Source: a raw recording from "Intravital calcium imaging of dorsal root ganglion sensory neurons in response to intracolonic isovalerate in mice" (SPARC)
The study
The authors image L6 dorsal root ganglia in living, isoflurane-anaesthetised NaV1.8-GCaMP6s mice of both sexes, aged 10-30 weeks, to test whether isovalerate (200 µM) given into the colon through a rectal catheter activates sensory neurons, and whether serotonergic signalling is involved. A separate group gets the 5-HT3 receptor antagonist alosetron 10 minutes beforehand.

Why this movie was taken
It is one of many recordings, one animal each in the examples listed, made to compare activity at baseline and after the enema, with and without alosetron. This mouse is in the isovalerate-only group. The ganglion was exposed by laminectomy and the spine held in a stereotactic frame. Single confocal view; grey is GCaMP6s in NaV1.8 neurons (brighter when calcium rises), lightly smoothed, gamma 0.7, one contrast for the whole movie. 2.37 µm per pixel; 431 frames, about 1 per second, from 0 to about 437 s. Movement is not corrected. The enema time, and which protocol step this file covers, are not recorded. The recording was not chosen for what it shows and may be uneventful.

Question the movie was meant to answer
Does the calcium signal of individual sensory neurons change during the recording, and if so, in which cells, when and how?

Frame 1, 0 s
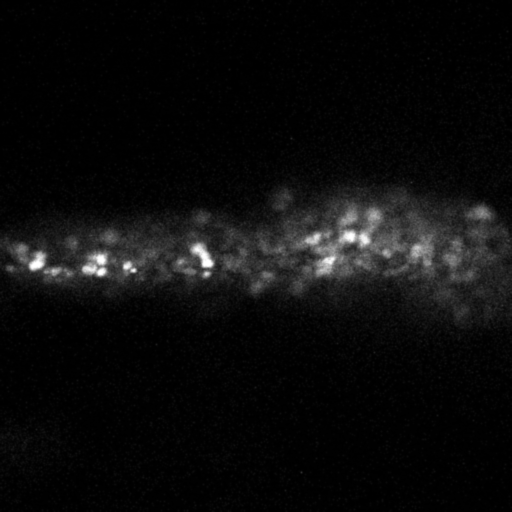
The L6 dorsal root ganglion holds the cell bodies of sensory neurons, each with one axon branch running to peripheral tissue and another to the spinal cord. The GCaMP6s reporter is restricted to NaV1.8 neurons, mostly nociceptors. In mice, some L6 neurons supply the distal colon through the pelvic nerve, but most supply other tissues, so only a minority should be able to respond directly to an enema.

In other work, enterochromaffin cells of the gut lining sense isovalerate, a microbial metabolite, and release serotonin, which opens 5-HT3 channels on nearby afferent endings. If the resulting spikes reach the soma, voltage-gated calcium channels open there and GCaMP6s brightens, then fades over seconds as calcium is cleared.

Here many somata glow faintly along the exposed ganglion, while a few stand out: compact groups toward its narrower end, an adjoining pair or short chain near the middle, and a looser cluster in the broader part. These cells may have raised calcium from ongoing firing or surgical injury, or may simply express more sensor or lie closer to focus. One frame cannot separate these, nor identify colonic neurons, so this is only a reference against which rises and falls can be judged.

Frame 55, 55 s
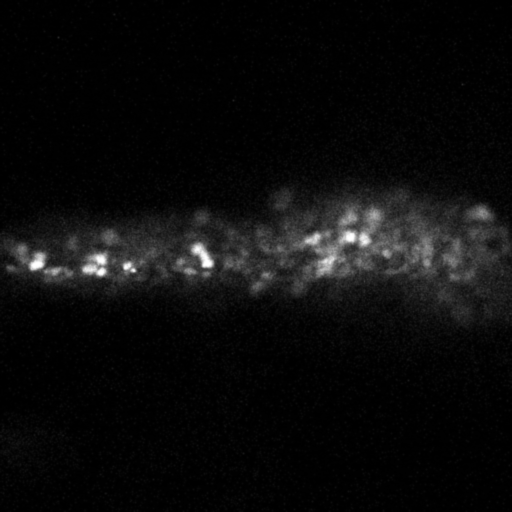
Several NaV1.8 neurons are already firing in separate bursts, each raising and then clearing its own calcium. One soma on the wide-end side of the broad cluster is bright but falling at 0 s, the tail of an earlier rise. It doubles within a few seconds at about 29-33 s and decays towards its starting level by 55 s. A second, on the lower side of the cluster, jumps by roughly 40% at about 12 and 42 s and drains over 20 s or so after each rise. A third, beside the central chain on its narrow-end side, rises at about 8, 27 and 50 s.

GCaMP6s falls with a time constant near 0.7 s after a single spike in vivo (PMC5898788), so rises that hold for seconds need trains of spikes or slow calcium clearance. The small spot just below the chain is also active: it peaks near 4, 18 and 30-34 s, with a last smaller rise at 48 s, and has lost more than half its signal by 55 s.

These changes are confined to single somata, which the tissue's small shifts cannot produce. The brightest cells of the narrow end, chain and cluster core show no such rise, so their glow more likely reflects strong sensor expression, focus or steadily high calcium. The active cells do not rise as one group, so nothing yet points to a shared colonic drive.

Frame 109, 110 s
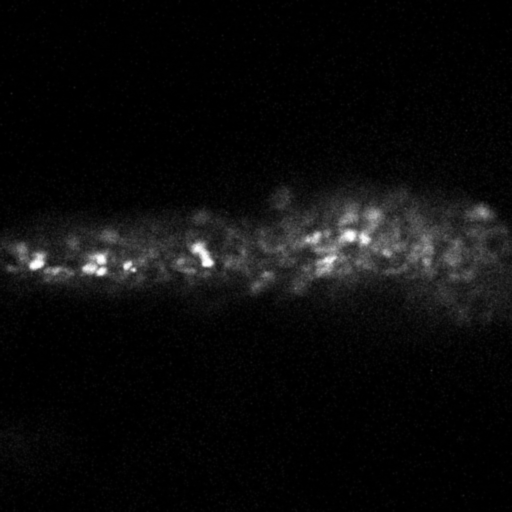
The wide-end-side neuron fires two more bursts, so its activity recurs. Its soma more than doubles within about 3 s at 67-70 s, drains to its starting level by about 90 s, rises again at 91-96 s and is falling by 105 s. The lower-side neuron of the broad cluster follows its own course, rising at 69-73 s and 98-101 s. Its rises are now near 12, 42, 69 and 98 s, a spacing of 27-30 s. The two cells rise almost together near 68 s but about 7 s apart in the next round, which suits separate sources of firing.

A soma lying between the central chain and the broad cluster, silent until now, makes one isolated transient at 76-78 s. It reaches about two and a half times its resting level, halves in about 3 s and is quiet again by the late 80s. This much quicker decay suits a single short burst, whereas the other two cells hold their rise and so probably fire longer trains. A dim soma in the upper part of the broad region peaks at 85 s, and the cell beside the chain rises twice more.

The bright narrow-end groups, chain and cluster core stay level. Active cells are scattered and do not fire as one group, so there is no sign of a shared response to the colon.

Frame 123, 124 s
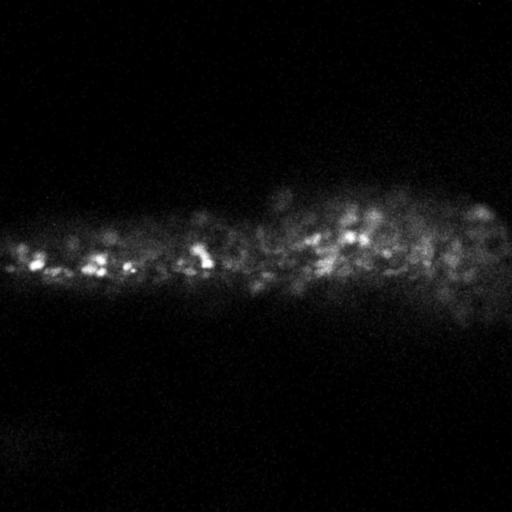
The small neuron just below the central chain fires a burst: its soma nearly doubles between 112 and 115 s and drains over the next ten seconds or so. The neighbouring chain cells do not change with it, so this is calcium entering one soma, not the tissue changing depth. The spot was active in the first 50 s and then fell quiet, so the burst shows it can still be driven.

The two strongly active neurons of the broad region are between bursts. The wide-end-side soma is back at its resting level by about 115 s, and the lower-side soma drains steadily from its 98-101 s burst towards its own resting level by 124 s.

Several dimmer somata fire briefly in the same 14 s: one toward the narrow end peaks at about 115 s, others at the lower edge of the narrow end and in the broad part at about 119-120 s, and two toward the wide end near 124 s. The cell beside the chain also rises again from about 119 s. Their peaks are spread over some 10 s and over the length of the ganglion, and the bright groups and core do not join in, so this looks like independent background firing and not recruitment by one stimulus.

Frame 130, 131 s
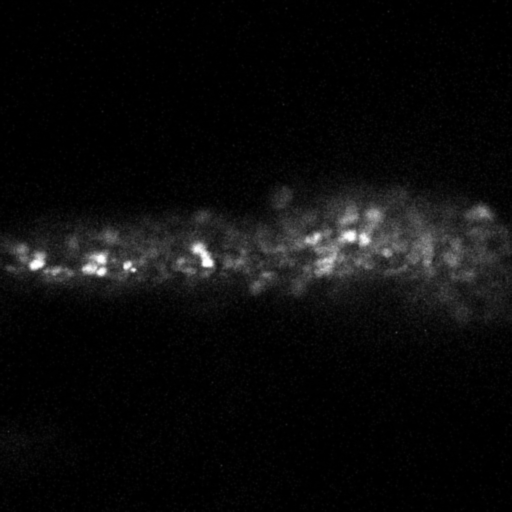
The two strongest of the active NaV1.8 neurons are at rest between bursts, while smaller bursts occur elsewhere. The lower-side soma is at its lowest level, having cleared the calcium from its rise at 98-101 s, and the wide-end-side soma stays at its resting level throughout these 7 s. The small spot below the central chain has also settled back after its burst at 115 s, a fall that fits calcium clearance and not a change in depth.

A dim soma between the chain and the broad cluster, near its upper side, rises to about twice its resting level by 125-127 s and is fading by 129 s. Another, closer to the chain, rises by about half between 129 and 131 s. The cell beside the chain peaks at about 124 s and is draining by 131 s. Such short, staggered events in single somata are what brief spike discharges give with GCaMP6s.

The bright narrow-end groups, central chain and cluster core keep their level. With firing spread over unrelated moments and places, there is still no sign of a shared colonic response.

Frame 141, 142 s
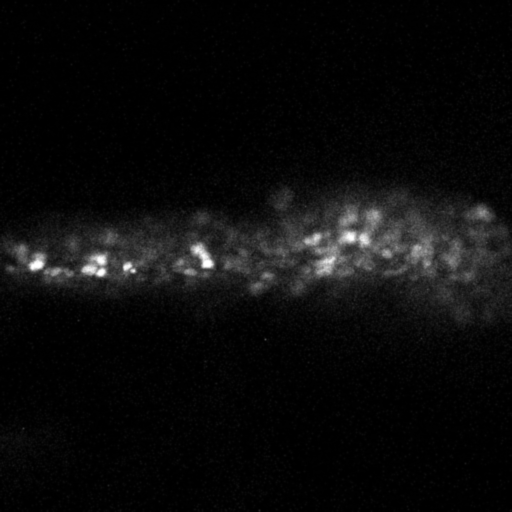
Both strongly active NaV1.8 neurons of the broad region fire, one after the other. The lower-side soma jumps by nearly half within about 2 s at 131-133 s and is already draining by 142 s. The wide-end-side soma more than doubles at 135-138 s, stays high through 140 s and has only begun to fall by 142 s. A fast rise, a hold of a few seconds and a slow fall are what a train of spikes gives as calcium enters the soma and is then cleared. Each rise is confined to one soma, while the cluster core beside them holds steady, so tissue movement cannot account for it.

For the lower-side cell this rise comes 33 s after the last, against 27-30 s before, so it keeps a fairly regular beat. The wide-end-side cell waited 44 s this time, against 24 s before, so it is less regular, and the two drift in and out of step.

A soma in the upper part of the broad region also peaks near 139 s, a smaller one nearby begins to rise at about 140 s, and the cell beside the central chain brightens from about 137 s. The enema time is unknown and no group rises together, so ongoing spontaneous firing is as plausible as input from the colon.

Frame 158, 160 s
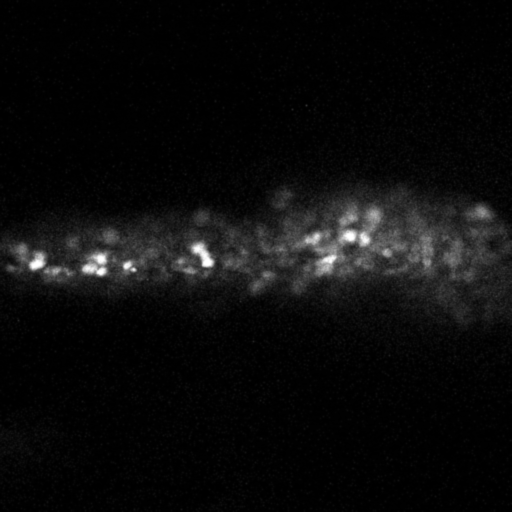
The lower-side neuron of the broad cluster completes one burst and starts the next. Its soma drains steadily from 142 s to its resting level at about 157 s, then jumps by about half within 2-3 s to reach its peak at 160 s. This is 27 s after the previous rise, close to its earlier spacing, so the cell returns to rest for only a few seconds before firing again. The change is confined to one elongated soma while the core beside it holds steady, which suits calcium entry during spikes.

The wide-end-side neuron is clearing its own calcium: its soma falls to half of its rise by about 146 s and is at rest by 155 s. Nothing new has started in it by 160 s.

Minor events continue elsewhere. A dim soma near the upper edge, before the broad cluster, peaks at about 146 s, one between the chain and the cluster rises weakly at 157-159 s, and the cell beside the chain stays active. The bright narrow-end groups and central chain keep their level, so there is still no coordinated response that would suggest colonic input.

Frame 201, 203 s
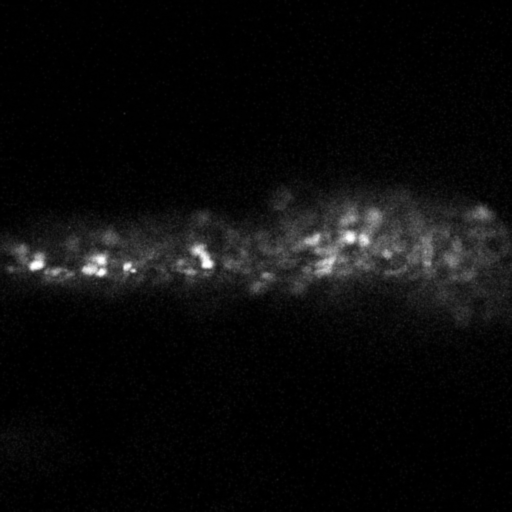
The two strongly active neurons of the broad region each fire another burst, and several quieter cells fire between them. The wide-end-side soma more than doubles at 166-170 s, is still high at 174 s, has fallen to about half by 178 s and is back at rest by about 190 s. The lower-side soma drains from its 160 s peak to rest by about 181-186 s, jumps again at 187-189 s and is draining by 203 s. Its spacing stays near 29 s.

At 183-187 s three or more silent or little-active somata around and beyond the central chain make brief rises: one beside the chain more than doubles, one on its narrow-end side rises by about two thirds, and the soma between chain and cluster that fired at 78 s doubles and halves within about 3 s. Their near coincidence could hint at a shared input, but with so many cells firing at scattered times a few will overlap by chance, and they are quiet again within seconds.

The cell beside the chain is active through 177 s, rests until about 200 s, then rises again at 201-203 s. The cluster core and narrow-end groups hold their level. The firing probably reflects ongoing activity in fibres from different tissues, or irritation from surgery, and nothing ties it to the colon.

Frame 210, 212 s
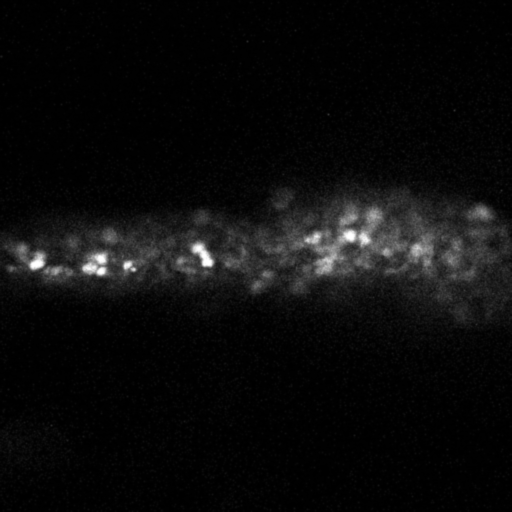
The wide-end-side neuron of the broad cluster starts another burst. Its soma is at rest through 209 s and has more than doubled by 211-212 s, while the small spot beside it and the cluster core barely change. A rise within about 2 s in one soma is what calcium entry during a train of spikes would produce. The decay is not yet visible.

This is its sixth rise so far, after those near 29, 67, 91, 135 and 166 s. The gaps range from 24 to 44 s, so the cell discharges repeatedly but without a strict beat, and each rise reaches about the same height. That constancy suggests a stereotyped burst, or a sensor near its ceiling.

The lower-side neuron is in the opposite phase: it is still clearing the calcium from its rise at 187 s and nears its resting level by 212 s. The cell beside the central chain is also draining, from its rise at 201-203 s. At least three neurons are therefore cycling independently, while the narrow-end groups and central chain hold their level. Nothing ties the activity to the colon.

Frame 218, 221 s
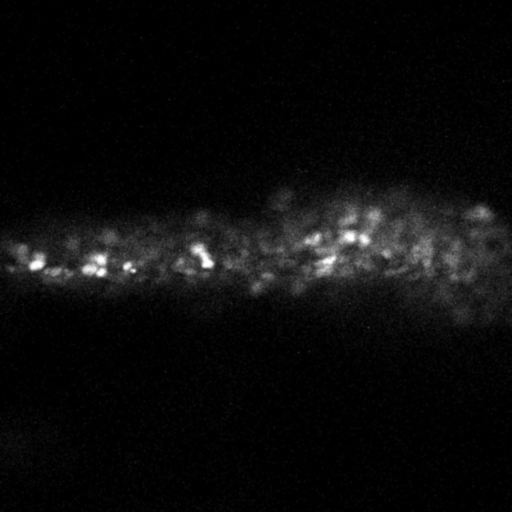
One NaV1.8 neuron clears its calcium while another fires. The wide-end-side soma is still bright at 213 s, has lost about half of its rise by 217-218 s and remains somewhat above rest at 221 s, as the spot beside it and the cluster core hold steady. This supplies the decay missing from the last note. After a single spike GCaMP6s falls with a time constant near 0.7 s (PMC5898788), so a half-fall of about 6 s suggests firing that tapers off, or slow calcium clearance in this cell.

The lower-side neuron is at rest to about 217 s and then jumps by about half between 217 and 221 s. This is some 30 s after its rise at 187 s, in line with its earlier spacing. The two cells peak at different times, and across episodes the lower-side cell follows the other by anything from about 2 to 22 s, so they are probably driven separately.

A soma in the upper part of the broad region also rises at 218-221 s and the cell beside the central chain starts again, but the bright groups stay level and no wider recruitment suggests a shared colonic drive.

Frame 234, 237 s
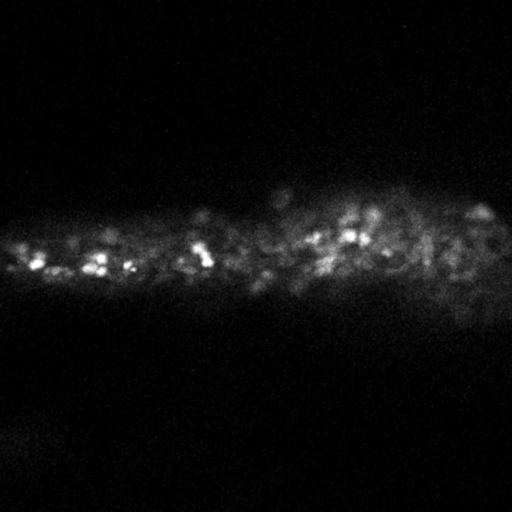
The lower-side neuron of the broad cluster holds its calcium high and then clears it slowly. Its soma stays near its peak to about 226 s, loses half of the rise by about 234 s and is close to rest at 237 s. A hold of several seconds before the fall suggests that firing continued after the first burst, because GCaMP6s fades within a few seconds of a short one. The cluster core beside it holds steady, so the fall is this cell's own.

The wide-end-side neuron finishes clearing its burst of 211 s, reaches rest by about 226-229 s and starts nothing new. The cell beside the central chain is active again, staying raised from about 224 s to the end of this stretch with only small dips, which suits closely spaced bursts that never let calcium clear fully. A few dim somata make weak, brief rises, such as one near 232 s just beside the cluster.

The narrow-end groups and central chain keep their level, so no wider recruitment points to a colonic response.

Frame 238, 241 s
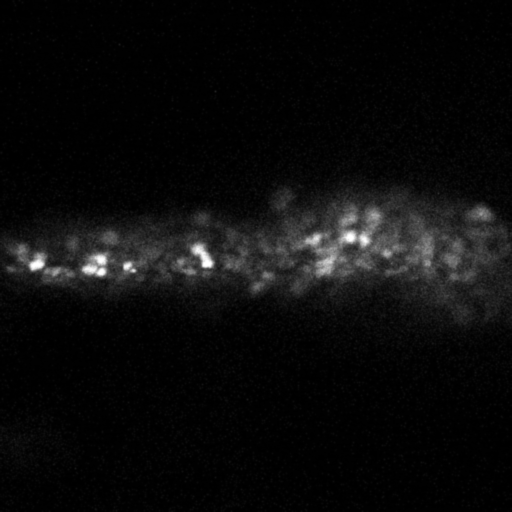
The strongly active NaV1.8 neurons are between bursts over these 4 s. The lower-side soma drains the last of its calcium from the rise at 217-221 s and is near its resting level, and the wide-end-side soma stays at rest, some 30 s after its last rise. Its gaps so far have run from 24 to 44 s, so the silence does not mean that its firing has stopped.

A smaller neuron fires instead: a dim soma between the central chain and the broad cluster rises by about half at 237-239 s and is already back near rest by 241 s. It made the same kind of brief rise near 45 and 131 s, so it discharges seldom and shortly, unlike the cells that hold their calcium for many seconds. The cell beside the chain remains moderately raised.

The cluster core, central chain and narrow-end groups hold their level, so there is still no recruitment that would suggest colonic input.

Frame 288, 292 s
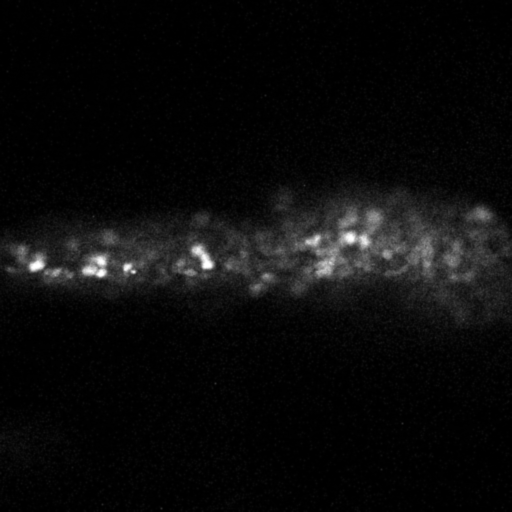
The two strongly active NaV1.8 neurons of the broad region each fire twice more. The lower-side soma jumps at about 246 and 270 s and drains slowly after each. With its earlier rises this gives gaps of about 24-34 s, regular enough to suggest a paced process in the cell or in the tissue it supplies. The wide-end-side soma rises at 252-257 s and again at 276-279 s, more than doubling each time, and is near rest by 292 s. Its gaps of 24-44 s remain looser, so the two cells are not driven by one clock.

Quieter neurons join in singly. A soma near the wide-end-side cell doubles at 249-252 s, its only rise so far, and one on the rim of the cluster core rises by more than half at 280-285 s. At about 249-253 s several dimmer somata also brighten weakly, but they are scattered and chance overlap is likely with this much background firing. The cell beside the central chain also keeps firing.

From about 245 s the ganglion also begins to drift sideways by a few micrometres, and the bright core starts to dim slightly. Because that change is slow and shared, it is probably a shift of tissue through focus; it does not produce the sharp rises. With no known onset and no recruited group, an enema response remains unsupported.

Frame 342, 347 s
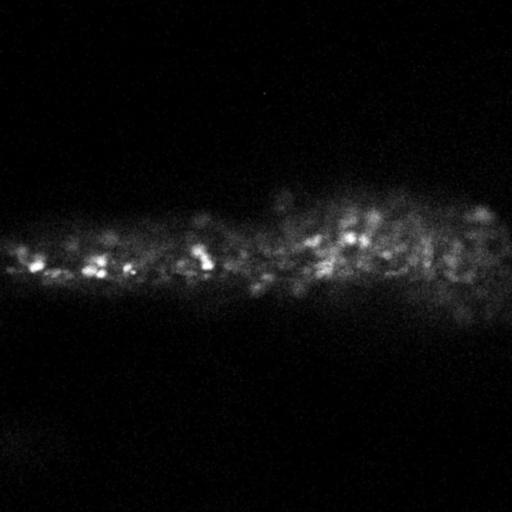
The small neuron below the central chain becomes active again after long near-silence. Its soma starts to rise at about 297 s, climbs in steps to nearly three times its resting level at 318-319 s and drains by about 340 s, with another small rise near 345 s. Since its early activity up to about 50 s it had shown one clear burst, at 115 s. The stepwise climb suggests repeated bursts arriving faster than calcium can be cleared. This is the clearest late change in any one cell, but without an enema time it cannot be called a response.

The paced neurons carry on unchanged. The lower-side soma jumps at about 297 and 324 s, 27 s apart, and the wide-end-side soma at 307-311 s, 31 s after its last rise. Neither speeds up or slows outside its earlier range.

A dim soma between the chain and the cluster rises by about 70% at 304-306 s, and one toward the wide end begins to rise at about 346 s. The cluster core, chain and narrow-end groups dim a little as the ganglion keeps drifting slowly, probably a focus shift. The active cells fire at different moments, so no recruited group suggests a colonic response.

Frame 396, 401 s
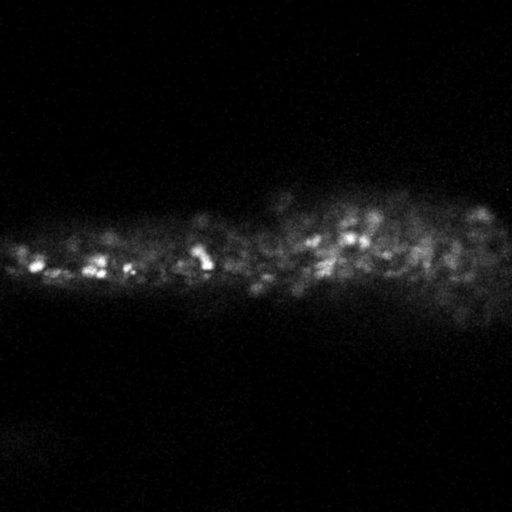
The small neuron below the central chain fires strongly. Its soma rises to about three times its resting level at 354-358 s, stays high, rises again at 371-375 s and is draining by 383-401 s. Together with its return to activity from about 297 s this is a real, lasting change in one cell, while the chain beside it does not brighten.

The lower-side neuron of the broad cluster jumps at about 356 and 387 s, some 31 s apart, and drains slowly after each, so its paced bursting continues. Its outline changes only because one elongated soma brightens within a group of overlapping cells. The wide-end-side neuron more than doubles at 348-351 s, is at rest by about 370 s and begins another rise at 401 s.

Other cells fire singly: one toward the wide end doubles at 349 s and again at 357 s, one on the upper edge before the broad cluster rises at about 378 s and again at 394 s, a dim one beyond the chain peaks near 377-380 s, and the one between chain and cluster rises at 386-388 s. Seven or so scattered somata start within a few seconds of 354 s, no more than chance overlap among this many active cells would give. The core and narrow-end groups do not rise, so a shared activation of colonic afferents is not shown.

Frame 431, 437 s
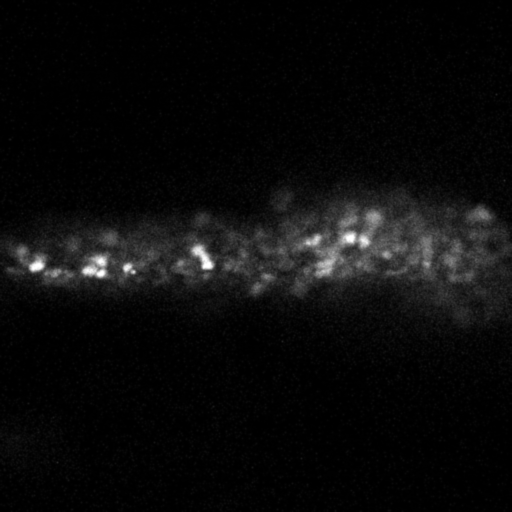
The NaV1.8 neurons go on bursting to the end of the recording. The wide-end-side soma rises at 401-403 s to well over twice its resting level, loses half of the rise in about 5 s and is at rest by about 420 s. The lower-side soma jumps at about 419-422 s, some 32 s after its last rise, and has drained to rest by 437 s. The small spot below the central chain settles back from its long activity, and the cell beside the chain fires once more, at about 424 s.

Quieter cells still contribute: one on the rim of the cluster core and one toward the narrow end rise near 404 s, one in the upper part of the broad region at about 417 s, and two more near 434 s. The bright groups do not join in, and the slightly dimmed core recovers in part, as tissue settling back towards focus would allow.

Over the whole recording, individual calcium signals clearly change, in a scattered set of cells that each keep their own timing. The overall rate of bursts does not visibly step up or down. No synchronous or lasting group response appears, but without an enema time this cannot show whether colonic afferents answered isovalerate.

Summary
L6 NaV1.8 neurons carry signals from peripheral tissues, including some from the colon, to the spinal cord; colorectal neurons are under a tenth of this ganglion (PMC6513768). When spikes invade a soma, calcium enters and GCaMP6s brightens, then fades.

Over 437 s at least about 30 scattered somata made sharp calcium rises with slower decays, among roughly 110-130 that can be made out. Three burst again and again. A wide-end-side soma more than doubled eleven times, at intervals of 24-53 s. A lower-side soma of the broad cluster rose about 40-50% fifteen times, every 24-34 s. A soma beside the central chain rose repeatedly, less regularly. A small neuron below the chain was active up to about 50 s, burst once at 115 s, then became active again from about 297 s, with large rises at 318, 358 and 375 s. Many others fired only one to five times.

The brightest narrow-end cells, central chain and cluster core made no such bursts, although their clipped centres could hide small ones. The core dimmed by about 12% by 360 s as the ganglion drifted some 5 µm sideways between about 245 and 350 s, which is probably a focus shift.

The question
Yes: the calcium signal of individual neurons changes clearly. For example, the wide-end-side soma rises within 2-3 s at 209-212 s and takes about 6 s to fall halfway, and a soma between chain and cluster reaches about two and a half times its resting level at 78 s and halves in 3 s. The changes fill single somata while neighbours stay level, and they do not follow the tissue's shifts, so movement does not explain them.

There is no step in overall activity: roughly 17-25 bursts occur per minute throughout. The cells are not recruited together beyond chance overlap. In another isovalerate ganglion of this dataset several somata do rise together, so such an event can be seen when it happens. The one notable late change is the small neuron below the chain. Without the enema time or protocol step, the movie cannot say whether isovalerate activated colonic afferents.

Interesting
1. The lower-side soma bursts almost like a pacemaker, with gaps averaging 29 s and varying by about 8%, while the wide-end-side soma is looser (37 s, 24%) and drifts in and out of step with it. Each could follow rhythmic input from its own organ, such as bladder or bowel contractions, or generate its own bursts; calcium release without spikes is also possible. Confidence is high for the rhythm, low for its cause. Nerve block, retrograde tracing and bladder and colonic pressure recordings would separate these.

2. More cells are active than expected: other work under anaesthesia found about 4-5% of neurons spontaneously active (PMC6625980, PMC5898788), or about 10% in controls (PMC11017743), whereas here it may be a quarter or more of visible somata. Methods and ganglia differ, so this is suggestive only. Surgical irritation, ongoing visceral input or an enema already given could all contribute. A long baseline before any enema would test this.

3. Decay differs between cells: some halve in 2-3 s, the wide-end-side soma in 5-8 s and the lower-side one in 10-13 s. A single spike decays with a time constant near 0.7 s (PMC5898788), so the slow cells probably fire long tapering trains or clear calcium slowly. Faster imaging with stimulated spike trains would tell which.

